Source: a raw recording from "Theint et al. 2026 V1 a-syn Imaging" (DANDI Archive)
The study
Lewy body dementias involve alpha-synuclein aggregates in cortical neurons and impaired visual perception. Thy1-jRGECO1a mice were injected in primary visual cortex (V1) with alpha-synuclein pre-formed fibrils, which seed aggregates, or a control solution, then imaged awake through a cranial window over the following months.

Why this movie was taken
It is one of many recordings of spontaneous or visually evoked activity, not chosen for its content. Awake, head-fixed mouse 901, upper layers of V1, 5 months after injection; the file does not say which injection it received. Two-photon imaging of jRGECO1a, a red calcium indicator that brightens when neurons and their processes fire; aggregates are not reported. Left: fluorescence. Right: same field, dF/F against each pixel's 30th percentile, 0% (black) to +85% (white); faint flickering grain is photon noise. By protocol, gratings in one of 8 directions were shown to the opposite eye for 1 s, with 3 s gray between; onset times and directions are not in the file. The clip is a 0-59.6 s excerpt, 150 frames, each averaging 4 raw frames taken at 10 Hz (0.4 s per frame). Pixels 1.1 µm. Frames were rigidly aligned (shifts up to 6 raw px) and smoothed; motion in depth remains, bleaching is uncorrected.

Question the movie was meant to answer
How does cortical alpha-synuclein pathology affect spontaneous and visually evoked neuronal activity in V1?

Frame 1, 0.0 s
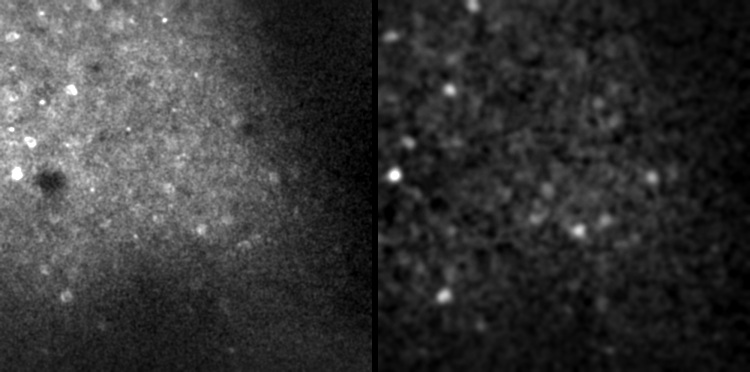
This is a patch of upper-layer primary visual cortex in an awake mouse, where pyramidal neurons, the main cells expressing Thy1-driven jRGECO1a, combine visual input relayed from the thalamus with local and long-range cortical input. When a neuron fires, calcium enters through voltage-gated channels and jRGECO1a brightens, then fades over hundreds of milliseconds as calcium is cleared. In healthy mouse V1, neurons fire sparsely, and many prefer particular grating directions. The experiment asks whether seeded alpha-synuclein aggregates, known from other work to disturb synapses and neuronal survival, change this activity; neither the aggregates nor this animal's treatment can be seen here.

At this moment a scattered minority of neurons is active. About half a dozen soma-sized spots stand well above their own baselines, the strongest beside the dark, unlabelled gap that is probably a blood vessel, while most of the tissue stays near baseline. The diffuse glow between cells comes from labelled dendrites and axons, the neuropil. Several small bright puncta have no dF/F counterpart, so they are probably indicator accumulated in lysosomes, or autofluorescence, rather than firing. One frame cannot separate a grating response from spontaneous firing, and the dim margins, likely poorly illuminated or shadowed, say little about silence there.

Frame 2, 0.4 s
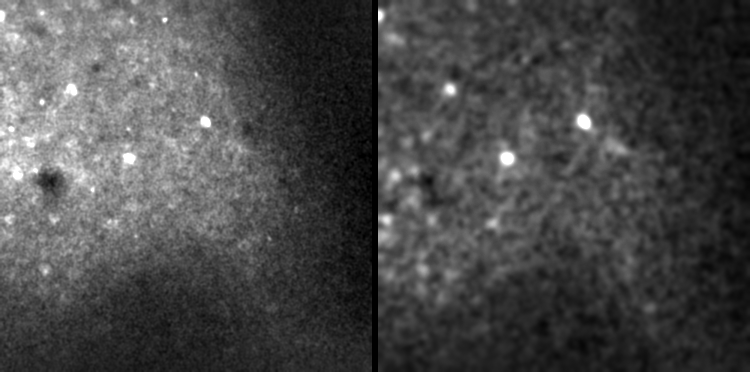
The active set of neurons turns over within 0.4 s. Two somata that were near baseline jump to the top of the dF/F scale, one mid-field and one toward the dim margin. Each probably fired a burst, since rises this large usually take several closely spaced spikes. A third cell, already active, stays bright and strengthens slightly, while the neuron beside the vessel falls back but remains above its own baseline, and several others fade into the surrounding glow.

The neuropil between cells roughly doubles its rise, from about 13% to 26% above baseline, which suggests many dendrites and axons became active together. The dim margins brighten too, probably with scattered light from the same tissue or from the screen. A grating onset or a spontaneous, arousal-linked volley could both do this, and one step cannot tell them apart.

The fading cells need no special explanation: in other Thy1-jRGECO1a mice, cortical signals halve in about 0.11-0.18 s once firing stops [PMC6181368]. The vessel, the puncta and the fine tissue texture stay in place, so the plane has not visibly changed.

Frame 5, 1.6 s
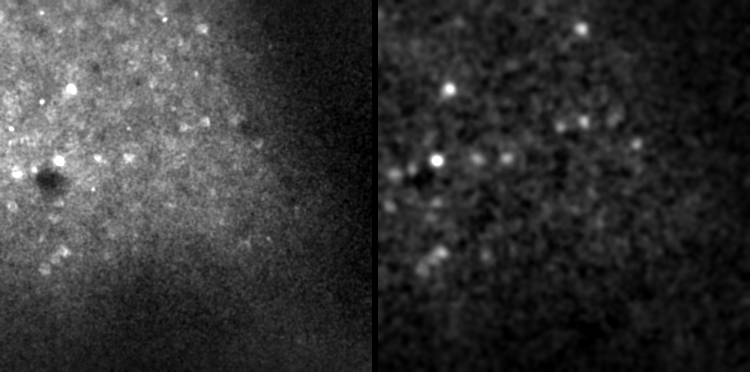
The shared volley dies away while a few neurons keep firing or take their turn. Neuropil calcium peaks at 0.8 s, nearly 30% above baseline, eases by 1.2 s, is back to about half its peak at 1.6 s, and so was strongly raised for about a second. That duration would fit a 1 s grating, but also a spontaneous or arousal-linked event.

The two neurons that jumped up at 0.4 s, mid-field and near the dim margin, both stay at the top of the scale through 1.2 s and then drop together by 1.6 s. Each probably kept spiking while the shared input lasted, and calcium was cleared once it stopped. At 0.8 s short processes beside the margin cell also brighten, probably its dendrites, carrying calcium from back-propagating spikes. The persistently active upper neuron stays bright throughout.

At 1.6 s a soma beside the vessel and another at the lit upper edge become active, against neuropil that is still about 13% above baseline. The field-wide decline is gradual and the tissue texture is unchanged, so it fits calcium clearance without any movement.

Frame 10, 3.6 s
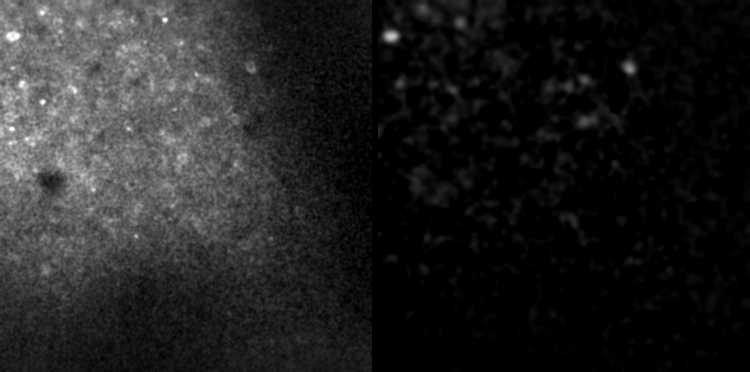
The network falls quiet, then a different group of neurons becomes active. The vessel-side soma and its companions from 1.6 s fade by 2.4 s, while the persistent upper neuron stays bright through 2.8 s, probably still spiking. At 2.8 s new somata light up abruptly: one at the tissue's lit upper corner, one at the dim margin, whose ring shape fits indicator excluded from the nucleus, and one above the vessel. More join at 3.2 s as neuropil calcium rises again to about 17% above baseline, suggesting a second shared volley that recruits mostly different cells.

This volley begins about 2.4 s after the first, too soon for successive gratings 4 s apart, so at least one was probably not a grating-onset response. Unlike the first, it is confined to the lit tissue and leaves the dim margins unchanged.

By 3.6 s the neuropil is back near baseline and only the corner and margin cells remain clearly raised, both weaker. Thy1-jRGECO1a signals in V1 halve in about 0.11-0.18 s [PMC6181368], so a 0.4 s interval is long enough for this fall if shared firing simply stopped. The puncta and tissue texture do not change, which argues against movement out of the plane.

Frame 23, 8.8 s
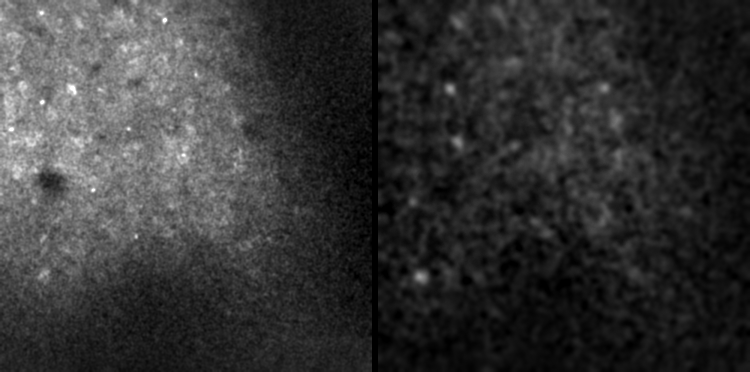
Firing passes through a brief shared rise, then a sparse, rotating pattern, and then neuropil activity rises again. At 4.4 s both cells that outlasted the second volley have faded and no soma stands out strongly. At 4.8 s neuropil calcium lifts to about 10% above baseline, with only a few moderately active somata, and it is gone by 5.6 s. From 6.0 to 8.0 s a few neurons brighten at a time, mostly different ones, while the neuropil is only slightly raised, so these cells probably fire in small groups rather than a population-wide volley.

Some neurons recur. The upper neuron that was active from the start is weak at 5.2 s, peaks at 7.2 s, fades, then partly rebounds by 8.8 s, suggesting separate bursts. The corner cell of the second volley fires again at 7.6 s and is still bright at 8.0 s.

At 8.8 s neuropil calcium rises broadly while only a few somata are moderately active, consistent with shared subthreshold or axonal drive, or cells outside this plane. The shared peaks at 0.8, 4.8 and 8.8 s are 4 s apart, as the grating cycle predicts. The dim margins brighten at each, so a little screen light may add to the tissue signal, but visual drive is now a reasonable guess.

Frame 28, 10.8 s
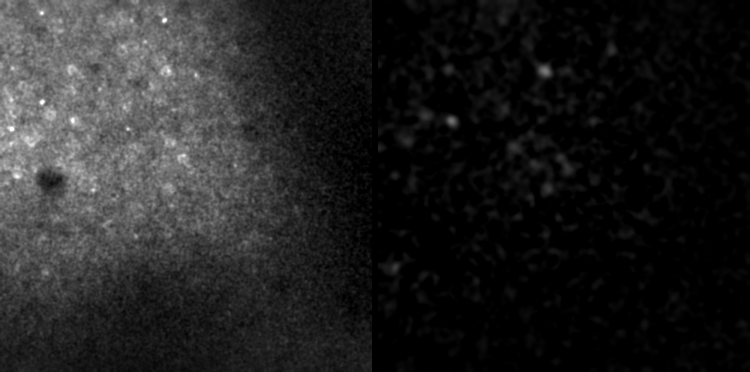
The broad neuropil signal subsides and leaves a sparse, rotating set of firing neurons. Neuropil stays raised at 9.2 s, declines through 9.6 s and is near baseline by 10.8 s, so any shared input to these dendrites and axons has probably ended.

Meanwhile individual cells take turns. A soma next to the vessel and a mid-field neuron rise at 9.6 s, and the mid-field one is gone by 10.0 s. One upper neuron is weak at 10.0 s, peaks at 10.4 s and is weaker by 10.8 s, as a short burst would be. Another appears at 10.4 s and holds, probably still spiking, while a neighbour active at 10.4 s vanishes.

The tissue texture and the puncta stay the same through these changes, so the turnover is best read as neurons starting and stopping rather than as the plane moving. The slow fall of the neuropil, over more than a second, is longer than the indicator's own decay and suggests that input tapers off. The sparse firing that follows cannot be assigned to a grating.

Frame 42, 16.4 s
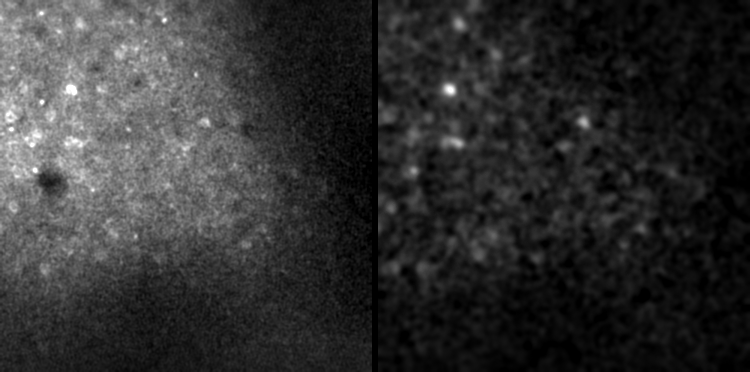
The network alternates between shared neuropil activity and sparse firing by changing groups of neurons. Both upper cells active at 10.8 s have faded by 11.6 s, as expected after brief bursts. Neuropil calcium rises at 12.8-13.2 s with few strong somata, then several neurons fire at 13.6 s, including two flanking the vessel. One of these reaches the top of the scale at 14.0 s and holds at 14.4 s, probably through further spiking, and is silent by 15.6 s, when a different neuron above the vessel dominates.

At 16.4 s the neuropil rises again as an upper neuron fires strongly, with weaker partners. It is the same upper neuron that was active during the first three seconds and again at 7.2 s, so this cell keeps returning.

The broad rises at 4.8, 8.8, 12.8 and 16.4 s come about 4 s apart, matching the grating cycle, so repeated visual drive is now more plausible. Few somata take part in each, which is what rotating grating directions and sparse, direction-selective neurons would give. Without onset times it remains an inference, and some screen light may reach the dim margins, which brighten on the same beat.

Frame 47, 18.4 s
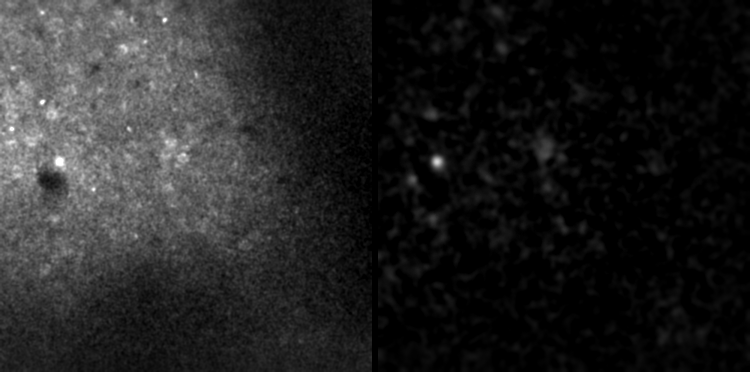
The shared activity of 16.4 s dies away, and the network returns to sparse firing dominated by one neuron beside the vessel. Neuropil calcium is still raised at 16.8 s, even as the somata weaken, then falls by 17.2 s. The strong upper neuron fades stepwise to a faint remnant by 17.6 s, slower than the indicator's own decay, so its firing probably tapers rather than stopping at once.

Other cells take over. A soma on the vessel's far side flares at 17.2 s and is fading 0.4 s later. The dominant neuron, on the vessel's opposite edge, is faint at 17.6 s and climbs through 18.4 s, suggesting spikes added over several hundred milliseconds. It strengthens while a slight neuropil rise at 18.0 s subsides, so its firing is not simply following local population activity.

The tissue texture stays constant, so these are changes in firing. The rise at 16.4-16.8 s fits the 4 s beat; the small one at 18.0 s falls between beats and hardly touches the dim margins, so it was more likely spontaneous.

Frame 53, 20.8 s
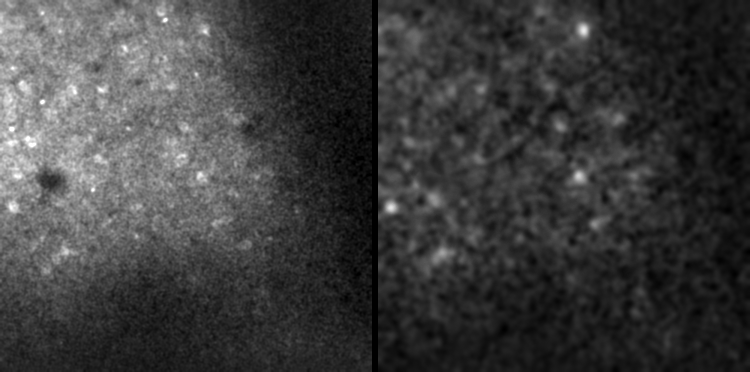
The network passes from sparse firing into another shared rise in activity. The dominant vessel-side neuron weakens at 18.8 s and is almost gone by 19.2 s, as expected once a burst ends and calcium is cleared. A mid-field neuron takes over, peaking at 19.2 s, fading by 20.0 s and rebounding at 20.4 s alongside a close neighbour, which suggests two separate bursts.

Neuropil calcium starts to climb at 20.4 s and is broadly raised at 20.8 s, to about 18% above baseline. A neuron at the lit upper edge and another across the vessel jump up as the mid-field cell fades and its neighbour stays active. A thin curved line also stands out, possibly an active neurite.

This rise again follows the last by about 4 s, strengthening the case for grating drive, with different cells recruited perhaps because direction changes. The dim margins brighten too, but lit tissue gains nearly four times as much signal. Stray screen light would add a similar amount everywhere, so most of the rise is probably calcium. Some new ring-shaped somata appear, so a slight change of plane may contribute to the change of cells.

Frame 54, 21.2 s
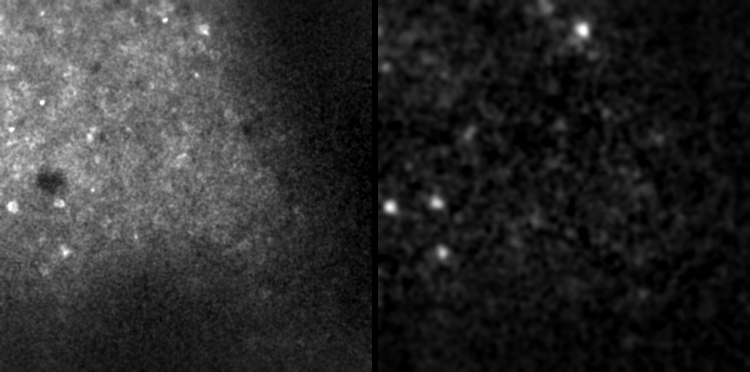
The shared rise subsides within 0.4 s, from about 18% to 7% above baseline, while four neurons stay active or strengthen. The lit-edge cell and the cell across the vessel reach the top of the scale. A soma just beside the vessel rises from moderate to strong, and another farther from it becomes more distinct, so these cells probably kept spiking as the surrounding neuropil fell. That separation suggests that their calcium reflects their own firing rather than the general glow.

The mid-field neuron and its weaker companions vanish together. Thy1-jRGECO1a clears fast enough for this [PMC6181368], so they may simply have stopped firing. Some ring-shaped somata lose definition, however, while those near the vessel sharpen, so the tissue probably also moved slightly in depth. Part of the exchange of cells could therefore be cells leaving and entering the plane.

The curved line disappears too; since a dark band ran alongside it at 20.8 s, it may have been a displaced process or capillary rather than an active neurite.

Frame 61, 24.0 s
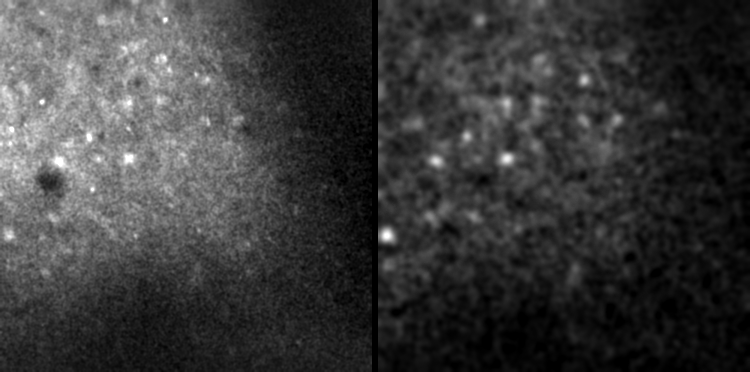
The network falls to its quietest state of this stretch, then many neurons become active together again. Only the lit-edge neuron is strong at 22.0 s. It stays strong through 22.4 s, about 1.6 s after it appeared, which suggests repeated spiking beyond one burst's decay, and it has faded by 23.2 s. The neuron farther below the vessel fades by 22.0 s but is bright again at 22.4 s, probably from a second burst. By 23.2 s only a few weak spots remain.

Neuropil calcium begins to lift at 23.6 s and is broadly raised at 24.0 s, to about 20% above baseline, when roughly ten somata brighten. The strongest are one bordering the vessel, one mid-field and one at the field's edge. The mid-field cell is the one that took part in the first volley of the clip. None is the lit-edge cell, so this volley recruits a largely different set.

The rise is strongest in well-lit tissue, so stray light is a minor part of it. It comes about 0.8 s ahead of the next 4 s beat, which would fall at 24.8 s. It may therefore be a spontaneous or arousal-linked volley arriving just before a grating rather than a response to one.

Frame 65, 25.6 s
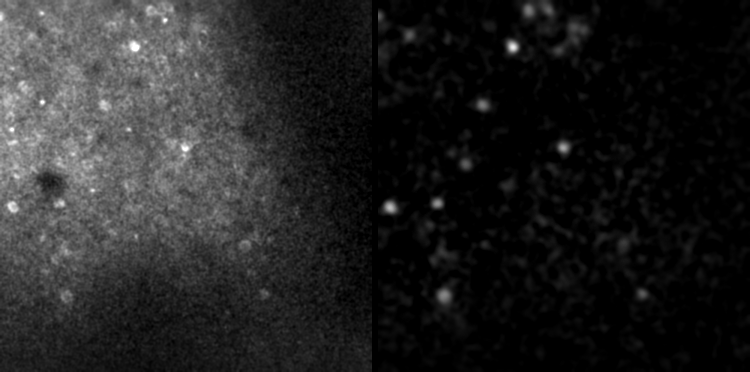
The activity comes in two close waves and then decays, while the active somata keep changing. Neuropil calcium dips to about 13% above baseline at 24.4 s, rises again to 17% at 24.8 s, falls at 25.2 s and is at baseline by 25.6 s. The second wave falls on the 4 s beat and the dim margins brighten with it, so it is probably a grating response added to a volley that began earlier.

The mid-field and field-edge neurons have faded by 24.4 s, though the one bordering the vessel persists until then. An upper neuron reaches the top of the scale at 24.4 s and has mostly faded by 24.8 s, when a different mid-field neuron flares. Both are short events of the kind a single burst gives, since Thy1-jRGECO1a halves in under 0.2 s [PMC6181368].

As the neuropil quiets, another group brightens at 25.2 s, including a different upper neuron that stays strong at 25.6 s and probably keeps spiking. A cell below the vessel weakens as several others emerge against near-baseline neuropil. This could be local firing outlasting the shared drive, but some ring-shaped somata also become clearer, so a few cells may have entered focus.

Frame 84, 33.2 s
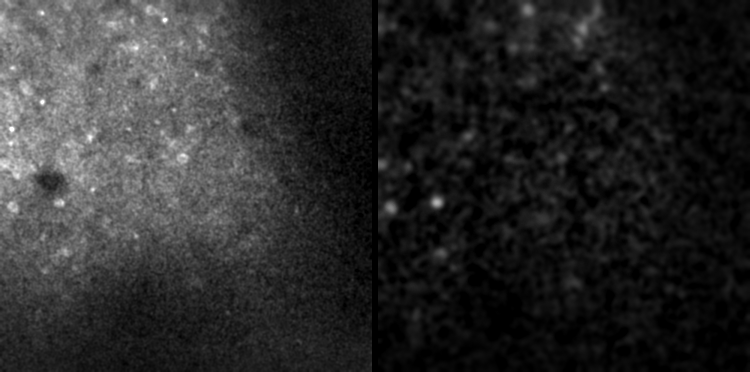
The network enters its deepest lull so far, recovers through a few neurons and a modest shared rise, then rises again. By 26.8 s the active neurons have gone and almost the whole field lies below baseline, with neuropil about 10% down; 28.0 s is much the same. Less synaptic drive, perhaps with lower arousal, is the likeliest reason: the puncta keep their brightness and the tissue texture does not change, so neither a loss of light nor a focus shift explains it.

Neurons return at 28.4 s, and at 28.8 s neuropil calcium rises to about 5% above baseline, on the 4 s beat. The neuron at the field's edge near the vessel and the one bordering the vessel are the strongest, with two mid-field cells. These mid-field cells are both weak at 29.6 and 30.8 s, but one peaks at 30.0 s and the other at 31.6 s, so they spike separately rather than moving through focus together. The field-edge neuron flares repeatedly from 28.4 s onward, probably through recurrent bursts.

A further modest rise peaks at 32.8 s, again on the beat, and neuropil is still about 6% raised at 33.2 s while the mid-field pair fades. The neuron bordering the vessel is bright again, and several active sites match those at 25.6 s.

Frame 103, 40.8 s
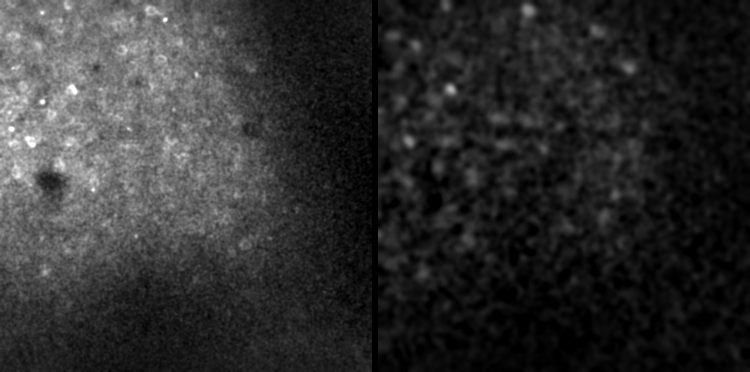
Shared neuropil activity keeps alternating with sparse firing, mostly on the grating rhythm but with extra volleys. At 33.6 s neuropil rises to about 15% with a dozen active neurons, 0.8 s after the beat, so it may be a late response or a spontaneous volley. By 34.4 s it has gone, leaving the field-edge neuron as the clearest active cell. It strengthens at 35.6 s, probably through another burst, as a mid-field neuron reaches the top of the scale against quiet neuropil. At 36.8 s neuropil calcium rises broadly while both cells weaken, so peak somatic firing and shared drive are not simply coupled.

Near-silence follows at 38.0-38.4 s, then at 39.2 s the neuron near the dim margin fires strongly with a smaller neuropil rise between beats. From about 39.2 s the tissue also looks like the plane seen before 20.8 s, and the upper neuron active then reappears by 40.0 s. The new set of cells is therefore partly a return of focus.

At 40.4-40.8 s the neuropil rises again, with two somata above the vessel and an upper-edge cell that was also active at 33.2 s. The rises at 36.8 and 40.8 s continue the 4 s series that includes 28.8 and 32.8 s, which makes repeated visual drive likely. Screen light may add to the 36.8 s rise, which reaches the dim margins.

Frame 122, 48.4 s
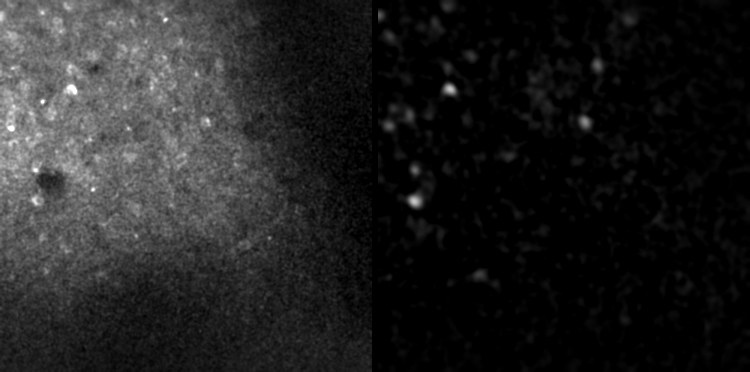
The network keeps cycling between shared and sparse activity, and a clear shared rise now falls outside the grating rhythm. By 42.0 s the neuropil has quieted while an upper neuron reaches the top of the scale. A neuron above the vessel is bright at 42.0 s, weak by 42.8 s and bright again at 43.2 s, suggesting two bursts. At 44.8 s, on the beat, neuropil calcium rises modestly and a cell near the lit upper edge fires strongly, holding for about two seconds. Several neurons then fire at 45.2-46.0 s as the neuropil falls.

The neuropil rises more clearly at 46.8-47.2 s, to about 12%, with two strongly active somata away from the vessel and others at the field's edge. The two somata are the mid-field and margin neurons that jumped up together at 0.4 s. Coming about 2.4 s after the beat, this rise is probably spontaneous or arousal-linked, so timing alone cannot make every rise a visual response.

The plane seems to shift slightly at 44.4 s and back by about 47 s, so part of this exchange of cells is focus. By 48.4 s neuropil is near baseline. One of the two bright cells remains, weakened; the other is almost gone. The recurrent upper neuron above the vessel is active again, and a vessel-side cell is newly bright.

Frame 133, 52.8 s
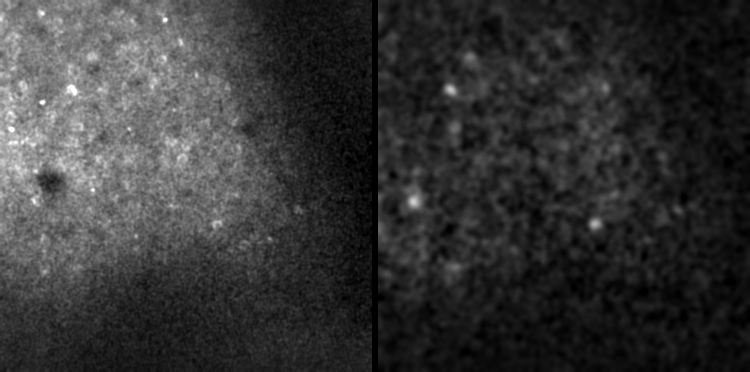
A few neurons now stay active for seconds rather than rotating, through two shared neuropil rises. Neuropil lifts to about 9% at 48.8 s, and at 49.2 s the vessel-side neuron reaches the top of the scale while the mid-field and margin cells fire together again. Neuropil quiets by 50.0 s, but the vessel-side neuron fades only gradually, and the neuron above the vessel remains raised throughout, probably through repeated spiking.

The margin cell dims sharply at 50.4 s, then is bright again at 51.2 s with thin processes aligned with its soma. These are probably dendrites carrying calcium from back-propagating spikes, so a further burst is likely. Several other cells also dim at 50.4 s, and the tissue texture is unchanged, so this looks like a shared pause in firing.

At 52.8 s that cell has gone, a soma near the lower lit border appears, and neuropil rises broadly, to about 13%. Both rises lie on the 4 s beat, consistent with grating drive. The latter spreads into the dim margins, so some screen light may be added to it, but the increase is much larger in the lit tissue.

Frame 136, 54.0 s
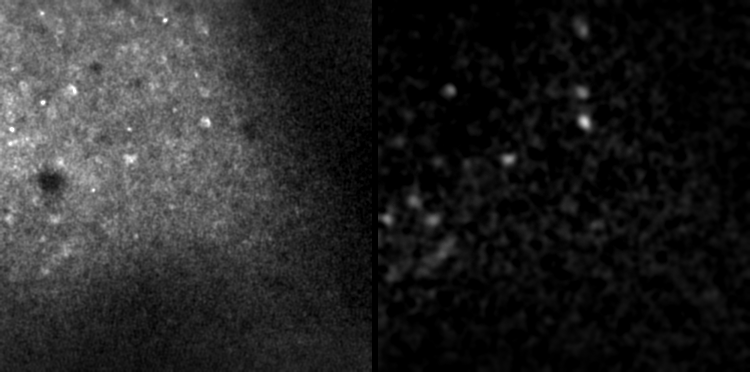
The shared rise ends as firing passes to a different set of neurons. Neuropil calcium eases at 53.2 s and is close to baseline by 54.0 s. The two long-active cells, the one above the vessel and the one beside it, hold through 53.2 s and then fade gradually, as expected if spiking tapers off and calcium is cleared. The soma near the lower lit border weakens and is gone by 54.0 s.

The mid-field neuron, barely raised at 53.2 s, reaches the top of the scale at 53.6 s and falls to about half by 54.0 s, which fits one short burst. In the same frame the neuron toward the dim margin also flares, with a short process beside it that is probably a dendrite invaded by back-propagating spikes. These are the two cells that fired together at 0.4, 47.2 and 49.2 s, so they probably share an input. The margin cell stays bright, so it may still be spiking. Weaker cells join above it and below the vessel.

These neurons peak as the neuropil falls, so late responses or local firing could explain them. The plane holds steady through 54.0 s, so the turnover is mainly a change in firing.

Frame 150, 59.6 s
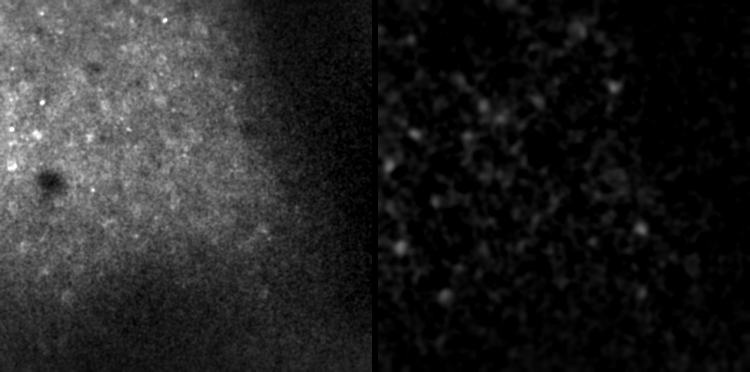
Firing passes through lulls and one shared rise, and the clip ends with many neurons weakly active. At 54.4 s a cell at the lit upper edge peaks while most neurons of the previous volley fade. It is nearly quiet by 55.2 s, returns at 56.0 s, is gone at 56.8 s and is back at 57.2-57.6 s beside a neighbour that is stronger by 57.6 s, suggesting separate bursts. Two neurons below the vessel also fade and return together, one reaching the top of the scale at 57.6 s. These cells were prominent between 21 and 38 s. The tissue texture also shifts toward that earlier plane at 54.4 s, so focus probably brought them back into view.

Neuropil rises modestly at 56.4 and 57.2 s in lit tissue, on either side of the expected 56.8 s beat. The drop in lit tissue at 56.8 s itself, while the dim margins stay bright, makes this the least clear cycle.

At 58.4-58.8 s cells and neuropil fall about 12% below baseline, and the dim margins, lit partly by scatter from the tissue, fall with them. The puncta keep their brightness and the texture holds, so a real lull in activity is likelier than a loss of light or focus. By 59.6 s neuropil and scattered somata recover modestly, between beats. An effect of pathology cannot be assigned.

